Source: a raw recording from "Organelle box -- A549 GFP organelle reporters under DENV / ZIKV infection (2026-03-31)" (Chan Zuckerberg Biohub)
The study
Live A549 human lung adenocarcinoma cells, each well carrying one of six GFP-tagged organelle markers, were imaged in 3D every 6 hours on a spinning-disk confocal. There were four conditions: two uninfected replicate wells, one Dengue-virus well and one Zika-virus well.

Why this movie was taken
It is one of many fields in a systematic collection, not chosen for what it shows. This field is from uninfected well B6, one of two control wells for this marker. Left panel: GFP-tagged RAB11A, a marker for recycling endosomes, as the archive's maximum projection, which may not span the full cell depth; gamma 0.7, fixed contrast, brightest parts can saturate. Right panel: label-free phase of the same field, one plane, reconstructed from brightfield. The scale is 0.352 µm per pixel. There are only 4 frames, at 0, 6, 12 and 18 h after the first; filming began a few hours after virus was added to the infected wells. Cells can move, divide or detach unseen between frames. No correction for bleaching, drift or focus was added. The predicted nucleus and membrane channels are not shown, and fields of one well may overlap.

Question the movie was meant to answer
Without added virus, how do the RAB11A signal and the cells' number, shape and arrangement compare across the four time points?

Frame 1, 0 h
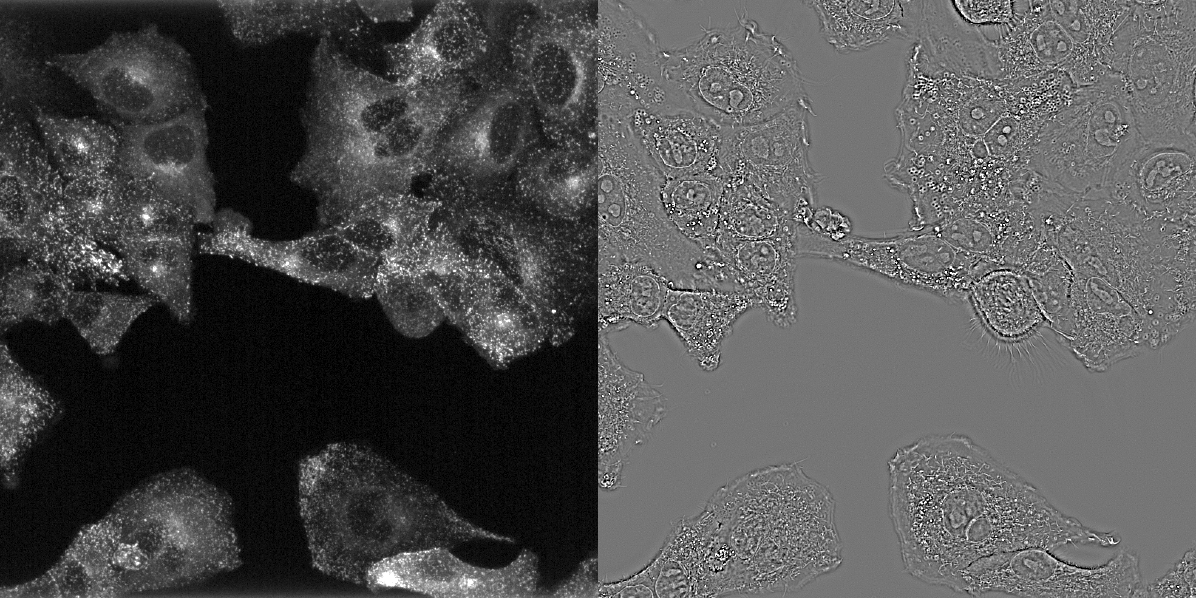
These A549 lung adenocarcinoma cells continually internalise membrane and receptors and return much of it to the surface. RAB11A, a small GTPase, helps drive the slower return route: in its GTP-bound form it sits on recycling endosomes and recruits effectors that link them to microtubule motors and myosin V [PMC6356010, PMC6328864]. In other cells this cargo includes transferrin receptor, integrins and cadherins, tying recycling to migration and adhesion. With no virus added, this well shows how the compartment and the population change through growth and time in culture alone, the baseline for Dengue and Zika.

The cells are now subconfluent, spread in cohesive islands with bare substrate over about a third of the field, and one elongated cell reaches across a gap, the thin end of its arm appearing to touch the next island. RAB11A marks scattered puncta throughout the cytoplasm, excluded from nuclei, and in several cells a bright juxtanuclear cluster, probably the pericentriolar recycling compartment. Other cells look hazier, perhaps with more cytosolic RAB11A or a different expression level. The tapered cell near the lower island carries puncta densely at one corner of its broad end and along its thin tail, suggesting polarised traffic, though one frame cannot give its direction of travel; a separate, much brighter cell lies along its side. At an island's margin, a rounded cell with fine retraction fibres and dim, diffuse RAB11A may be entering or leaving mitosis, or detaching; a small blebbed body near the bridging cell is probably dying.

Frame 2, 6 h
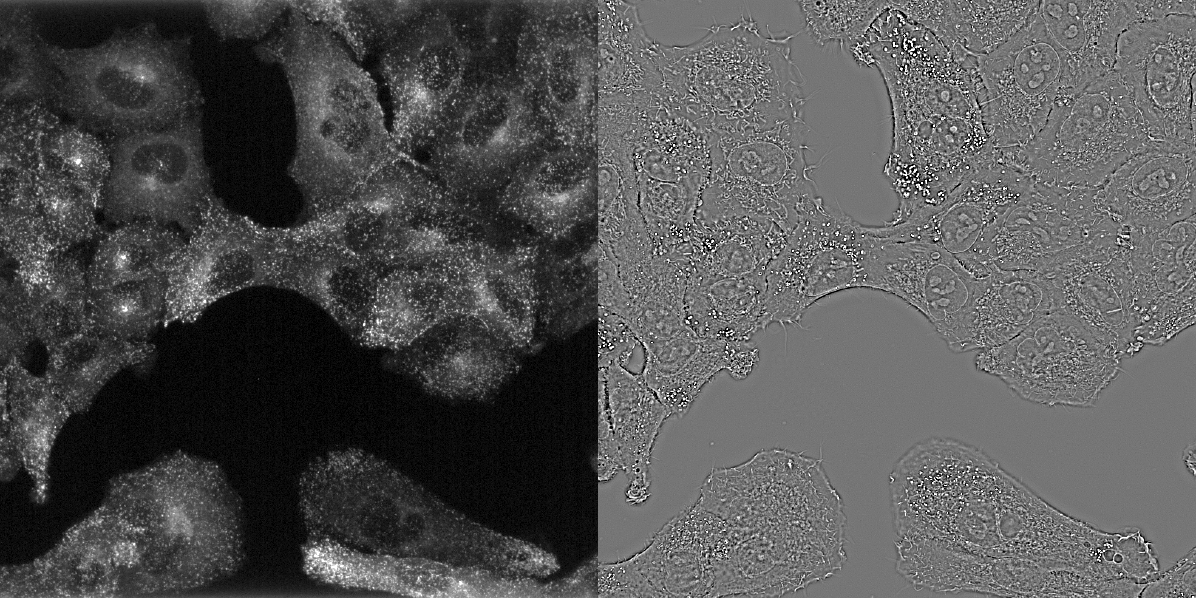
The islands are fusing more firmly: where the elongated cell had reached across with a thin arm, a broad bridge now stands with two nuclei along it. Its smooth, inward-curving free edges suggest tension, probably from actomyosin cables held between adhesions. RAB11A puncta are dense at the bridge's end against the opposite island, which would fit recycling of integrins or cadherins to a widening contact, though cargo is not labelled. Whether the leading cell migrated across or divided is lost in the 6 h gap.

Beside the rounded cell's former site, about 20 µm further into the open, a flat cell with a deeply lobed or double nucleus now carries scattered puncta and a hazy perinuclear concentration. If it is that cell re-spread, this favours mitotic rounding over detachment, and the nucleus would hint at incomplete division; it could equally be a neighbour. The blebbed body is no longer visible.

Next to the gap, the granular cell has narrowed and drawn away from a neighbour, yet its RAB11A stays hazy, suggesting a lasting cell-to-cell difference. The tapered cell has lengthened, and its RAB11A has shifted: the dense corner has faded to about half its peak, while the former thin tail is now a broad, ruffled end packed with puncta. Recycling endosomes thus favour a new, active-looking end, probably as the cell repolarises, although the brighter cell along its side may add some signal there. Elsewhere puncta and juxtanuclear clusters persist without obvious overall change.

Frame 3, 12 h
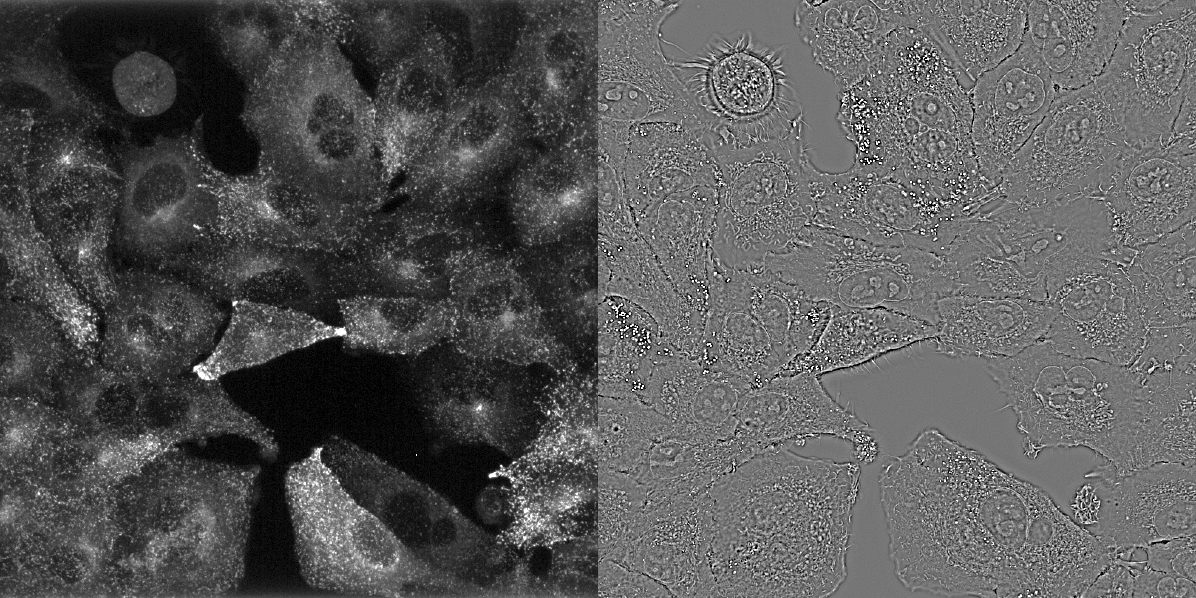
The epithelial sheet is closing its gaps as cells spread and slide past one another: bare substrate falls from about 24% to 7% of the field, the bridge has become a continuous band, and the lower left cells have joined the upper island. Cells rich in RAB11A puncta now also line the lower gap where the field's edge had been empty, so cells probably moved in from outside. On the remaining gap's border, a cell is stretched into a wedge with smooth concave sides, implying tension between its anchored corners. RAB11A is brightest at two of those corners, perhaps recycling endosomes gathering to turn over adhesion proteins there, though crowding in thin, contracted tips could contribute.

Near the upper gap, a cell has rounded up with radiating retraction fibres and no visible nucleus. A flat cell with a juxtanuclear RAB11A cluster stood there 6 h earlier; the rounded cell's RAB11A is diffuse with no bright cluster. This fits mitosis: in HeLa cells the RAB11 effector FIP3 is likewise cytosolic in early mitosis and returns to membranes late in division [PMC3310825]. Chromosomes are not shown, however. A small granular body at the lower gap is probably a dying cell.

The bright cell that lay along the tapered cell's side now occupies the flank of its broad end, with its own nucleus, a plain case of neighbours rearranging. Elsewhere, juxtanuclear clusters persist.

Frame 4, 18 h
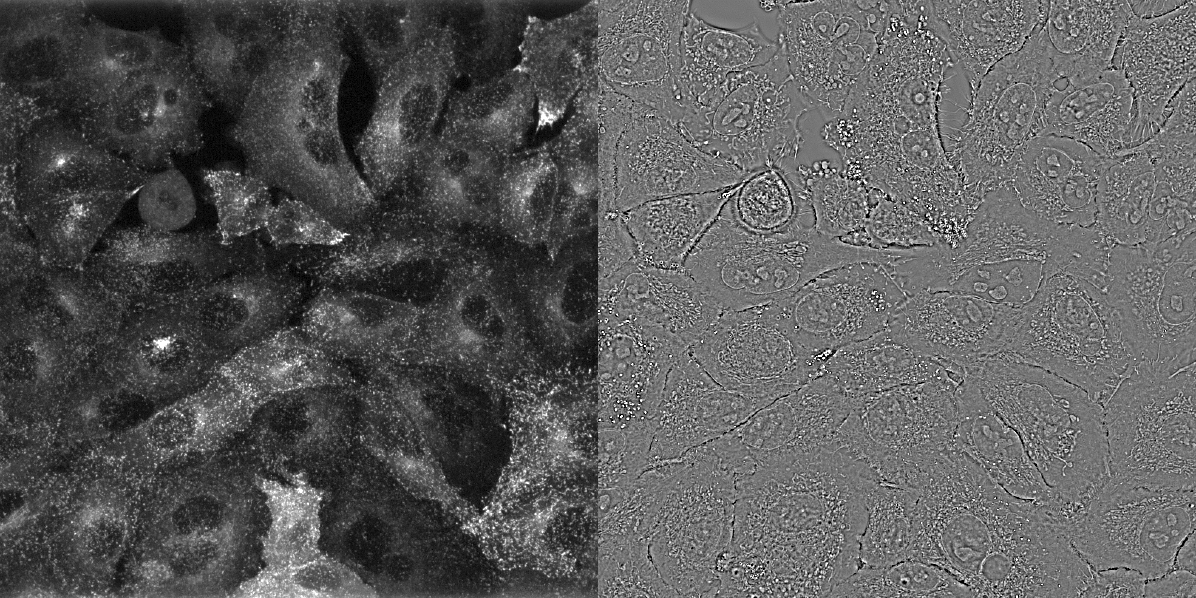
The monolayer is now nearly confluent, with only about 1% of the substrate bare: cells have spread into the central opening from its borders and meet along continuous junctions. Closing a gap this wide, roughly 90 by 30 µm, within 6 h probably took migration and spreading more than division. One area still dark for RAB11A there is covered by a flat cell in phase, so it marks low expression or a thin cell, not bare substrate. Only small gaps remain higher up.

The wedge-shaped cell can no longer be identified at its old position. RAB11A-rich tips now mark a pair of small, angular cells beside an upper gap, more than 40 µm away. At 12 h a single flat cell with similarly coarse puncta lay exactly there, so the pair are more likely its daughters than the wedge's. Bright corners therefore recur on compact cells at free edges, but if this pair has just divided, incomplete re-spreading could explain their tips as well as tension does.

Two flat, nucleated cells, each with a juxtanuclear RAB11A cluster, occupy the earlier rounded cell's site, consistent with completed mitosis and reassembly of the recycling compartment. Another cell has rounded where a flat cell with a juxtanuclear RAB11A band had been, again with diffuse RAB11A. Elsewhere, puncta and juxtanuclear clusters persist, and bright and dim cells still sit side by side: over 18 h, this uninfected well's clearest change is crowding, with no uniform shift in RAB11A.

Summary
RAB11A's recycling endosomes return internalised membrane and receptors to the surface, a route that in other cells supports migration and adhesion. At 0 h these uninfected A549 cells formed cohesive islands, two of them linked only by one cell's thin arm, with RAB11A in scattered puncta and, in several cells, a juxtanuclear cluster. By 6 h that link was a broad bridge with RAB11A dense at one end, and a tapered cell's RAB11A had shifted from its broad corner to its newly ruffled tail. By 12 h the bridge was a continuous band and the central gap had shrunk, bordered by a wedge-shaped cell with RAB11A-bright corners. By 18 h cells covered the centre, leaving only small gaps higher up. Migration and spreading probably did most of the closing, with division and entry from outside the field adding cells. Rounded cells with diffuse RAB11A appeared at 0, 12 and 18 h; two flat cells with RAB11A clusters later occupied the 12 h cell's site, consistent with completed mitosis, which was not itself seen, while the 0 h cell's fate is less clear. RAB11A's role in closure is inferred, since neither cargo nor recycling was measured.

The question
The movie answers clearly for arrangement and partly for RAB11A and cell number. Bare substrate fell from about 33% of the field (0 h) to 24% (6 h), 7% (12 h) and 1% or less (18 h). Cells at free edges were angular, tapered or wedge-shaped, whereas cells within the sheet became flat and closely packed. A count by eye in phase gives about 30 cells at 0 h and 42 at 18 h, but without tracking, division cannot be separated from entry. RAB11A stays punctate with juxtanuclear clusters in some cells and large cell-to-cell differences at all four times. Its median over cell-covered area fell only about 5% in 18 h, so no uniform shift is evident; modest changes could be hidden by uncorrected bleaching, projection and cell flattening. One field cannot represent the well, though two other control fields, one from the second control well, also filled in with a similarly steady median.

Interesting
1. RAB11A concentrates at the corners of small, angular cells beside gaps (12 and 18 h), and similar cells occur in the other control well. Recycling endosomes may gather where adhesions bear tension. Confidence is moderate for the pattern and low for the cause, because thin, contracted tips also crowd signal and the 18 h pair may be newly divided. Imaging every few minutes with a cytosolic volume marker and paxillin, with and without myosin inhibition, would test this.

2. Rounded cells show diffuse RAB11A without a bright cluster (0, 12 and 18 h), suggesting that endosomes disperse or RAB11A leaves membranes during mitosis. The RAB11 effector FIP3 is known to be cytosolic in prophase and metaphase and on membranes by telophase [PMC3310825], and in the other control well two small, round, paired cells, probably finishing division, each carry a bright RAB11A spot. Confidence is moderate; out-of-focus light from a tall cell could contribute. A DNA marker, full-depth stacks and membrane fractionation of synchronised cells could distinguish these.

3. A granule-rich cell beside the upper gap keeps hazy RAB11A throughout; its paired nuclei, seen at all four times, make it likely the same cell. The granules could be lipid droplets, lysosomes or lamellar bodies, and the haze could reflect reporter expression or an altered recycling state. Confidence is moderate for identity and low for cause. Frequent tracking, organelle dyes, endogenous RAB11A staining and transferrin recycling assays would help.

